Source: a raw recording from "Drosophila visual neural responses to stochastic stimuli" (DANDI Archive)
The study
The authors image neurons of the motion-detection circuit in the optic lobe of living fruit flies by two-photon microscopy during visual stimulation. They alter ion channel expression in single cell types to ask how the timing of inputs to the direction-selective T4 and T5 cells relates to the speed tuning of motion detection.

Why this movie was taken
It is one of many recordings made to measure the responses of individual cell types, with and without manipulation. This is a control female with no manipulation listed; others in the set carry RNAi against the channels cacophony or slowpoke in Tm3. The single grey panel shows axons of Tm3 neurons, medulla inputs to T4, with GCaMP6f (brighter when calcium rises). The clip is an excerpt, 0 to 59.69 s, 195 frames about 0.31 s apart, each averaging 4 raw frames, so faster changes are blurred. Times assume 13 Hz; the series header says 3 Hz, taken to be an error. Stimulus content and times are not stored, and the scale is not recorded. Contrast is fixed, with 1 px smoothing. Stored frames appear already motion-corrected; black margins or jumps can remain, and horizontal stripes or uniform flicker are probably stray stimulus light. Orientation may be rotated or mirrored.

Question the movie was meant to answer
How does calcium in Tm3 axons of an unmanipulated fly vary over time and between places during a visual stimulus session?

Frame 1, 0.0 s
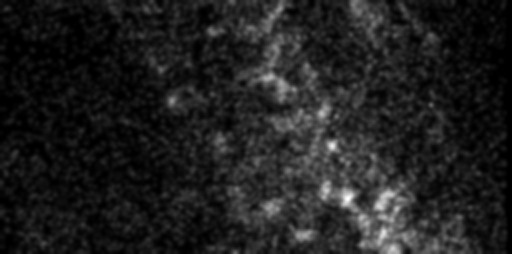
Tm3 neurons carry brightness information through the fly's medulla. From other work, they receive input largely from L1, pooling several neighbouring columns, and synapse in medulla layer M10 onto T4 dendrites, with a further axon to the lobula (PMC4496578). They respond to light increments (ON), and in a calcium study their response to a 1 s light step decayed slowly under a static surround but faster when the surround moved (PMC10256145). T4 compares Tm3 with other inputs that differ in timing and position, and so becomes direction-selective. When a Tm3 axon depolarises, voltage-gated channels such as cacophony admit calcium that drives transmitter release, while calcium-activated slowpoke potassium channels help repolarise it. Both are presumably intact in this control fly, so the recording offers a baseline for how strongly and how synchronously the axons respond.

At this moment many Tm3 axons already give a clear GCaMP6f signal, with the band of terminals far brighter than the nearly empty ground around it. Compact bright spots, probably presynaptic swellings, stand out along faint threads that look like axon shafts, and the densest group sits at one edge of the field, where terminals may be crowded together. One frame cannot tell whether the brighter swellings have high calcium, more indicator, or simply lie better within the optical plane; only changes over time will separate resting brightness from visually driven activity.

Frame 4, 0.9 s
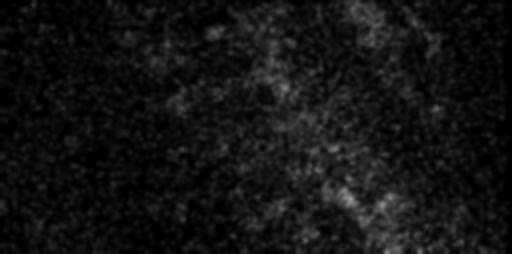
The Tm3 axons probably let calcium fall over this interval. Their swellings are still bright at 0.3 s, then fade over the next two frames. One isolated swelling loses nearly all its excess signal by 0.6 s, while the crowded terminals fade more slowly and stay faintly visible. A patch of neuropil at the far end of the field changes less, so a uniform drop in stray light cannot account for all of it.

Hundreds of milliseconds fits GCaMP6f releasing calcium as pumps and buffers clear it, probably after an ON response that began before the clip; no rise is visible here. The tissue does not slide sideways while the signal drops, so displacement is not the cause, although a small slip in depth, which would dim small swellings most, cannot be excluded. A return at the same places would help decide. The first frame therefore probably caught the axons near the end of a response, not at rest.

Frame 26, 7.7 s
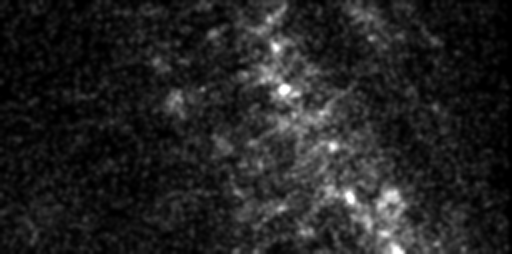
Calcium in the Tm3 axons reaches its resting level by about 1.5 s and stays there until 4.9 s, apart from a weak flicker in a few swellings near 2.2 s, then rises sharply along the band of terminals within about 0.6 s. Many columns light up together by 5.5 s, as expected if a shared brightness increase drives them through L1, though the stimulus is unknown. The same swellings return in the same places, which strengthens the calcium reading over focal drift. The neuropil patch at the far end also brightens, but far less, so it probably holds weakly responding Tm3 processes; the empty ground away from the axons stays nearly flat, which argues against stray light.

The main swellings stay bright through 7.7 s, too long for one brief calcium pulse decaying at GCaMP6f's usual rate. Calcium sags near 7.1 s and climbs to a higher level at 7.7 s, so drive probably continues or repeats. Small swellings beside the band are already strong at 5.5 s and weaken by about 7 s, and only some recover at 7.7 s, so terminals differ in how long they respond, perhaps because they view different parts of the stimulus.

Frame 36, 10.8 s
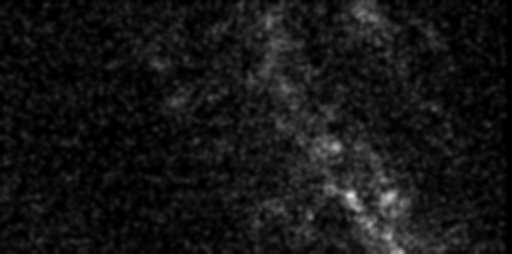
The Tm3 axons seem to be driven again before calcium falls across most of the band. The terminals brighten together at 8.6 s, dim by 9.2 s, recover at 10.2 s and are much fainter at 10.8 s. These partial rises favour repeated drive over one sustained response, though frame-to-frame flicker means I would not assign a rhythm.

Two swellings beside the band also brighten at 8.6 s, so those noted as fading after 5.5 s probably can respond again. They weaken by 9.8 s and do not share the band's 10.2 s recovery, further evidence that columns differ in their drive.

The final drop takes at most about 0.6 s, plausible for GCaMP6f unbinding as pumps clear calcium once entry slows. The crowded terminals keep some signal while those farther along the band nearly vanish. The far neuropil patch persists, arguing against a uniform light change, but swellings change shape and fine processes blur, so a focus slip may exaggerate the fall.

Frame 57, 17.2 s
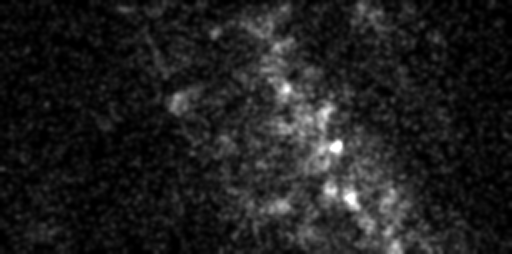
The Tm3 axons complete their fall to low calcium, stay quiet for several seconds, then respond again across the band. By 11.7 s most swellings have faded, and the band is barely above noise until about 15.4 s, a true resting period of nearly four seconds. Calcium starts up at 15.7 s and by 16.0 s the same terminals have returned together; most are brighter still at 17.2 s. A rise within about 0.6 s followed by further growth suggests shared ON drive that continues or repeats, with calcium entry outpacing clearance. This onset comes roughly 10.5 s after the last, perhaps a new stimulus epoch, but two onsets do not establish a period.

The response is not a uniform rescaling: mid-band swellings now dominate, while one crowded terminal that was prominent at 10.8 s recovers less. The isolated swelling beside the band joins in. The far neuropil patch dims and recovers with the band, by a smaller fraction, which fits weakly active or partly out-of-focus Tm3 processes. The tissue keeps its place through the rise, so a focus change is at most a minor contribution.

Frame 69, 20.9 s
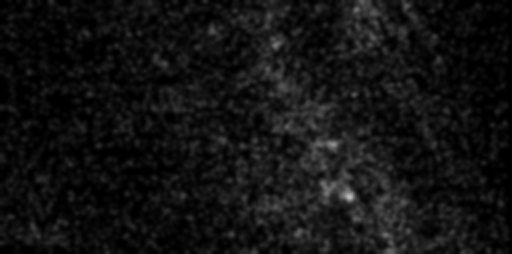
The Tm3 axons hold calcium high for another three seconds, then lose most of it almost together. The mid-band swellings stay bright to 20.3 s. The band dips slightly by 18.2 s and then makes a stronger rise at 19.1 s, when terminals toward the crowded end reach about twice their 17.2 s level, with a further brief rise at 20.0 s. That pattern fits drive that continues or repeats, with calcium entry balancing clearance. The isolated swelling beside the band fades by 17.8 s, recovers in part at 18.8 s and has faded again by 20.3 s while the mid-band stays high, so it probably receives different input.

By 20.9 s only faint traces remain at the brightest swellings. The response above rest falls to about a fifth within 0.6 s, which suits calcium clearance and GCaMP6f unbinding once drive ends. The tissue stays in place during this fall, so movement does not explain it. The far neuropil patch falls less.

Both fully seen responses last roughly 5 s, and their ends fall about 10 s apart, which suggests repeated stimulus epochs without proving them.

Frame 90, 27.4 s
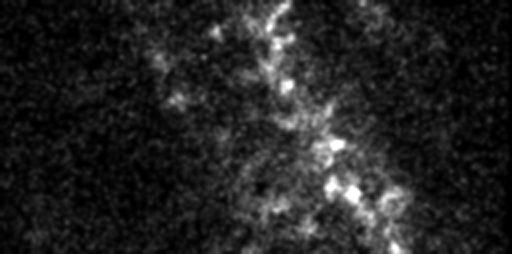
The Tm3 axons finish clearing calcium, rest for several seconds and then respond a third time. The last bright swellings have faded by 22.2 s, and the band stays barely above noise through 25.2 s. At 25.5 s the same terminals come on together, moderately, within one frame. Calcium sags at 26.2 s, then climbs again from 26.5 s and is about three times further above rest at 27.4 s than at the onset. This build-up in two steps is not what a single brief ON transient would give, so drive is probably repeating or growing, and calcium from it sums faster than pumps remove it.

Onsets now fall near 5.2, 15.7 and 25.5 s, so a repeating stimulus epoch of about 10 s is more convincing than spontaneous activity, though stimulus times are not stored. Swellings beside the band also join in, so this drive reaches many columns.

The far neuropil patch brightens only modestly and the empty ground hardly changes, which argues against stray light as the main cause. Swellings and a connecting process sharpen at 27.4 s, so better focus may add to the apparent rise.

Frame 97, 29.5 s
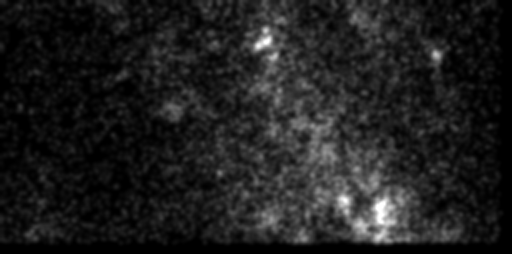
The Tm3 axons let calcium sag after the early peak and then raise it again, until the tissue moves and the last frame becomes a poor readout of activity. The response falls to a little over half its 27.4 s height by 28.0 s, then recovers across most of the band to about 85% by 29.2 s. This second rise, nearly 4 s after onset, resembles those at 8.6 and 19.1 s and favours renewed drive over a single settling response. Terminals differ: of two adjacent mid-band swellings, one fades progressively by 28.9 s while its neighbour stays bright, perhaps because calcium entry declines sooner there, although small focus changes could contribute.

The shift is already starting at 29.2 s. Between then and 29.5 s the brightest mid-band swelling vanishes, while terminals near one end of the band stay bright, a compact pair stands out toward the other end and an isolated spot sharpens off the band. Dark margins appear as well, so the fly's brain probably shifted and brought other swellings into the optical plane. Calcium clearance alone would not produce this exchange, and I would not take it as the end of the third response.

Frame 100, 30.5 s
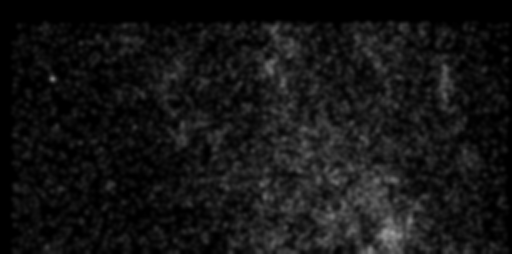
The Tm3 axons probably end their third response here, but the brain is moving at the same time, so neither the size nor the exact moment of the calcium fall can be trusted. The terminals still bright at 29.5 s, near one end of the band, dim somewhat by 29.8 s and are reduced to a diffuse haze by 30.2 s. A fall over about a second, between 9 and 10 s after the last one, fits stimulus drive ending and pumps clearing calcium, but movement may have brought its start forward.

The tissue also changes in ways that clearance would not cause. The compact pair toward the other end gives way to a thin branched process at 29.8 s, and the off-band spot is replaced by an elongated one by 30.5 s, when the dark margin has switched to the opposite edge and the displacement is largest. Other parts of the axons have probably entered the optical plane. The falls near 10.8 and 20.9 s came without such movement, so movement is not needed to explain the end of a response.

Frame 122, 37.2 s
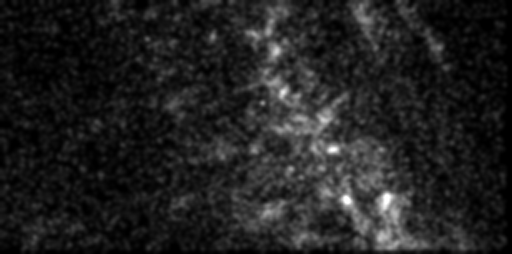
The Tm3 axons finish clearing calcium after the brain resettles, rest, and then respond a fourth time. The large margin is gone by 31.7 s, when a few swellings are still faintly visible. They sink almost to noise by 32.6 s and stay there through 35.1 s. Low signal without a large displacement makes it more likely that the third response really ended and was not just moved out of the optical plane.

Calcium begins to rise near 35.4 s, and by 36.0 s it is up along the whole band. It sags at 36.6 to 36.9 s and is higher than before by 37.2 s, the same stepped start as in the third response. The onset, about 10 s after the last, strengthens the case for a repeating stimulus driving many columns, with calcium entry again outpacing clearance.

The gain is uneven: one mid-band swelling is already bright at 36.0 s and by 37.2 s has changed mainly in shape, while its neighbours are brighter. Oblique processes beside the band also sharpen, so focus may contribute to the later increase.

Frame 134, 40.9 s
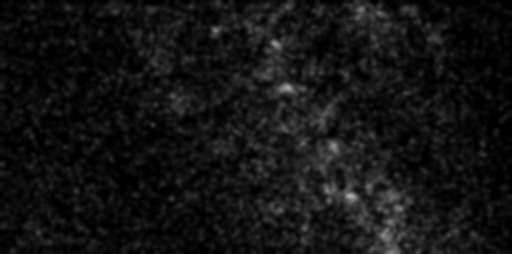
The Tm3 axons keep their fourth response going until about 40.3 s, roughly 5 s after onset, with a second and larger build-up partway through, and then calcium drops across the whole band. Most terminals weaken to a low near 38.2 s, brighten together from 38.8 s, peak around 39.4 s, and by 40.9 s only dim traces remain. The second rise comes a little over 3 s after onset, much as at 8.6 and 19.1 s in earlier responses. The drive may therefore contain a repeated brightness change, which would renew calcium entry before pumps have cleared the first load.

Terminals still differ: a swelling toward the sparser end is strongest at 39.4 s and stays high to 40.3 s, while one mid-band swelling peaks at 38.8 s and has lost much of its signal by 40.0 s.

The final fall takes at most 0.6 s, about 10 s after the last, and the dim swellings stay in place. It therefore probably reflects drive ending and calcium clearance. A slight focus change remains possible.

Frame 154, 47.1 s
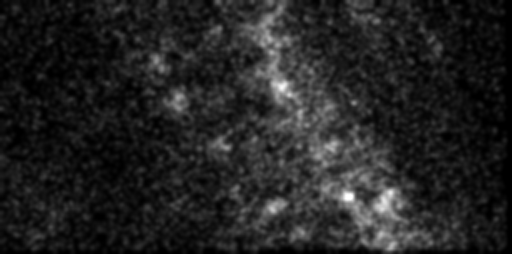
The Tm3 axons finish clearing calcium, rest for about 4 s and then respond a fifth time. Most swellings are near noise by 41.8 s and the band stays quiet through 45.2 s. By 45.8 s the same terminals have returned; calcium holds at that moderate level for about a second and then steps up along most of the band at 47.1 s. This onset again comes about 10 s after the last, so the axons are very probably following a repeating stimulus.

The build-up is uneven. One swelling near the crowded end is already bright at 45.8 to 46.2 s, while the sparser end gains most afterwards. Beside the band, two swellings are clear at 46.2 s and two more by 47.1 s, forming a spaced row that may be terminals of neighbouring columns, some driven later. The far neuropil patch gains a smaller fraction than the band and the empty ground little, against a uniform light change. The brain jumps briefly at 46.8 s, when the main swellings are displaced and partly lost, and it is back in place at 47.1 s. The step between those two frames is therefore exaggerated, but the level at 47.1 s is still well above that before the jump.

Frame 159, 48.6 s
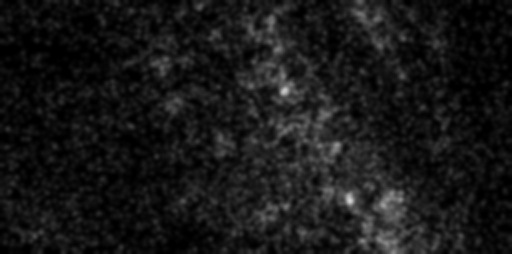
The Tm3 axons reach an early peak in their fifth response and then let calcium sag, though brain movement distorts part of the decline. Mid-band swellings are brightest at 47.4 s. At 47.7 s nearly all of them smear into a diffuse haze as a dark margin widens, and the compact ones return at 48.0 to 48.3 s, so that abrupt loss is mostly displacement or defocus, not calcium clearance.

By 48.6 s the main swellings are back in place but dimmer than at 47.4 s, and much of the band between them has faded. Calcium entry has therefore probably slackened, letting pumps gain ground. This sag comes about 2 to 3 s after onset, like those near 18.5 and 38 s, and a renewed rise soon would support a two-part drive.

The row beside the band also weakens, with the swelling nearest the crowded end already fading at 47.4 s, perhaps because its column's drive ended sooner. A process across the band brightens at 48.6 s, which argues against a uniform light loss but leaves a focus change possible.

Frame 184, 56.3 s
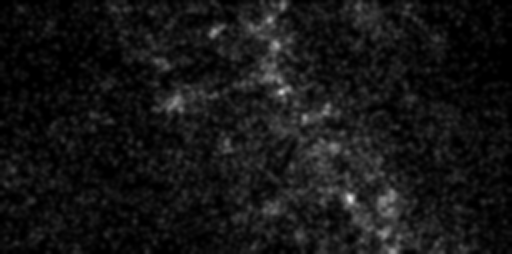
The Tm3 axons complete their fifth response with the predicted second rise, then clear calcium, rest and begin a sixth. From 49.2 s terminals brighten along the whole band and hold to 50.2 s, most strongly in mid-band swellings, one of which was dim at 48.6 s. This rise some 3.5 to 4 s after onset matches earlier epochs and supports a drive containing a second brightness change, although the stimulus itself remains unknown. It reaches only about 60% of the height of most earlier second rises, so this response is the weakest so far. By 51.1 s most of that signal is gone, consistent with calcium entry slowing and pumps catching up, and the band stays low through 55.1 s apart from a weak flicker in mid-band swellings near 54 s.

At 55.4 s the axons respond again, about 10 s after the last onset, and calcium rises within one frame. The sparser end and swellings beside the band rise as strongly as in any earlier onset, while the mid-band is only moderate. After 55.7 s calcium sags, so by 56.3 s the band has already lost part of this first step. Terminals therefore differ in when, or how strongly, they are driven. The far neuropil patch hardly changes, arguing against stray light, but a newly sharp process linking one swelling to the band leaves a focus contribution possible.

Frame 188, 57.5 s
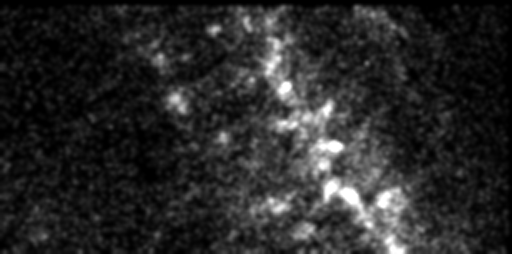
The Tm3 axons now mount the strong phase of their sixth response, and most of the calcium rise comes within about 0.6 s. The first, moderate step sags further by 56.9 s but stays above rest, as in the stepped starts of earlier responses. Two mid-band swellings then lead at 57.2 s, and by 57.5 s terminals along nearly the whole band are bright, with the band at its highest in the recording so far. GCaMP6f can follow a rise this fast, which suggests that a strong, shared ON drive opens calcium channels in many columns almost together, with small differences in timing. The peak comes about 2 s after onset, close to the delay of the 27.4 s peak in the third response, so it is probably set by the stimulus sequence. A full response at this point also shows that the weak fifth one was not a lasting loss of responsiveness.

Swellings beside the band also rise, though less than the mid-band, so they probably receive weaker drive or lie partly out of focus. A bright swelling now tapers into a visible process, probably connected axon. The far neuropil patch brightens modestly and the tissue hardly moves, so better focus may add to the gain but is unlikely to explain it.

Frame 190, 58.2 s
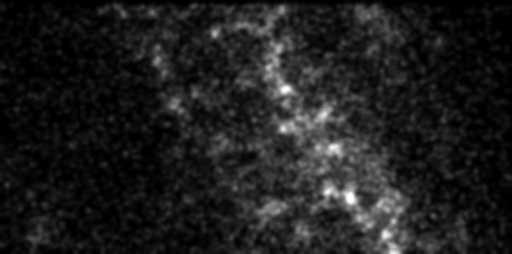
The Tm3 axons begin to lose calcium straight after their sixth-response peak, but do not return to rest. Terminals along the whole band dim by 57.8 s and by a similar step again by 58.2 s, when the response still stands at about 60% of its peak above rest. This is slower than the falls that ended earlier responses, so calcium entry has probably slackened without stopping while pumps clear the load and GCaMP6f releases it. The partial loss resembles the early sags of previous epochs, so I read it as a dip within the response and not its end; a second rise would support that.

The decline is uneven. One of the two leading mid-band swellings stays brightest, its neighbour falls further, and a small swelling near them almost disappears. Calcium may clear at different rates, or some columns may still be driven. Swellings beside the band weaken too. A fine process linking one of them to the band emerges at 58.2 s as the tapering axon fades, so a slight focus change probably contributes to these local differences.

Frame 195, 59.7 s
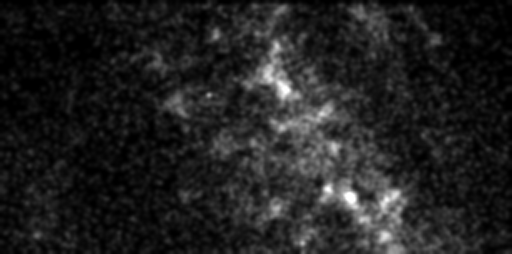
The Tm3 axons produce the predicted further calcium rise of their sixth response, and calcium is easing again as the clip ends. The sag deepens to 58.5 s, then terminals along the band brighten together by 58.8 s, and most are strongest at 58.8 to 59.1 s. Renewed drive has probably reopened calcium channels before pumps cleared the first load. The peak comes about 3.7 s after the 55.4 s onset, much as in earlier epochs, and is slightly lower than the one at 57.5 s.

The decline differs between terminals: one mid-band swelling loses a large part of its signal by 59.4 s, while bright swellings on either side persist through 59.7 s. They may be driven for different times, though a slight focus shift could favour some. The far neuropil patch shares the rise only modestly and slightly earlier than the band's maximum, and the empty ground stays flat, arguing against stray light. The response has not returned to rest, so its full duration remains unknown.

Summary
Tm3 neurons carry brightness increases, received largely from L1, to T4 dendrites in the deep medulla. Depolarisation admits calcium into their terminals and drives transmitter release; GCaMP6f reports that calcium, not voltage or release. In this control fly, the clip opens at the end of a response, and calcium reaches rest by about 1.5 s. It then rises along the terminal band in repeated episodes beginning near 5.2, 15.7, 25.5, 35.4, 45.5 and 55.4 s. Each complete episode lasts about 5 s and is followed by about 5 s of low calcium; the sixth was unfinished at 59.7 s. Episodes often start with a moderate step, and all show a sag and a later rise near 8.6, 19.1, 29.2, 39.4, 49.5 and 59.1 s. Probably a repeating stimulus drove many columns together, with calcium entry outpacing clearance during drive and pumps restoring rest afterwards: most endings lose roughly two thirds to four fifths of the response within 0.6 s. The fifth response was the weakest, but the sixth reached the highest level, so there is no progressive loss. Brain movement distorted 29.2 to 31.4 s, 46.8 s and 47.7 s, so local losses there are not reliable calcium falls.

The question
The movie answers this partly. Over time, Tm3 axon calcium alternates between rest and band-wide responses every 10 s: compare the low band at 15.1, 25.2, 35.1 and 44.9 s with responses at 17.2, 27.4, 37.2 and 47.1 s, roughly three to four times brighter. A control recording from another fly also alternates about every 10 s, which supports a stimulus cycle over a private rhythm. Between places, terminals rise and fall together within the 0.31 s frame time. Mid-band swellings and crowded terminals usually respond most, about three to four times their resting signal, while swellings beside the band change about two- to two-and-a-half-fold and sometimes fade sooner (8.6 to 10.2 s, 18.8 to 20.3 s). The far neuropil patch follows the band weakly, so it is not a passive control; the empty ground stays nearly flat, against stray light. Without stimulus times, ON selectivity and response delay cannot be measured; averaging hides fast kinetics, focus changes limit site-by-site comparison, and the brightest swellings reach the display ceiling, which flattens their peaks. One fly cannot show effects of channel manipulation.

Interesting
1. All six responses contain a sag and another calcium rise about 3.5 s after onset, and several also step up near 2 s (27.4, 57.5 s). The stimulus may contain several brightness changes, or network feedback may reshape steady drive; in other work, a moving surround makes Tm3 calcium decay faster during a light step (PMC10256145). I am confident of the recurrence, not its cause. Aligning unaveraged frames to stimulus records, then testing single light steps with static and moving surrounds, would separate these.

2. Neighbouring terminals differ in duration, as at 28.9 and 59.4 s. They may see different parts of the stimulus, although Tm3 pools several columns (PMC4496578), or clear calcium differently. Confidence is moderate to low because focus varies. Map receptive fields, then give each column the same flash alongside a calcium-insensitive marker.

3. The fifth response is weaker than its neighbours, and the brain jumps twice during it (46.8 and 47.7 s). The other large movement falls at the end of the third response, but other endings came without movement, so movement is not tied to stimulus offset. Defocus may lower the signal, or the fly's behavioural state may change Tm3 gain; either link is speculative. Film the fly during volumetric imaging with a structural marker, and compare calcium with and without movement.

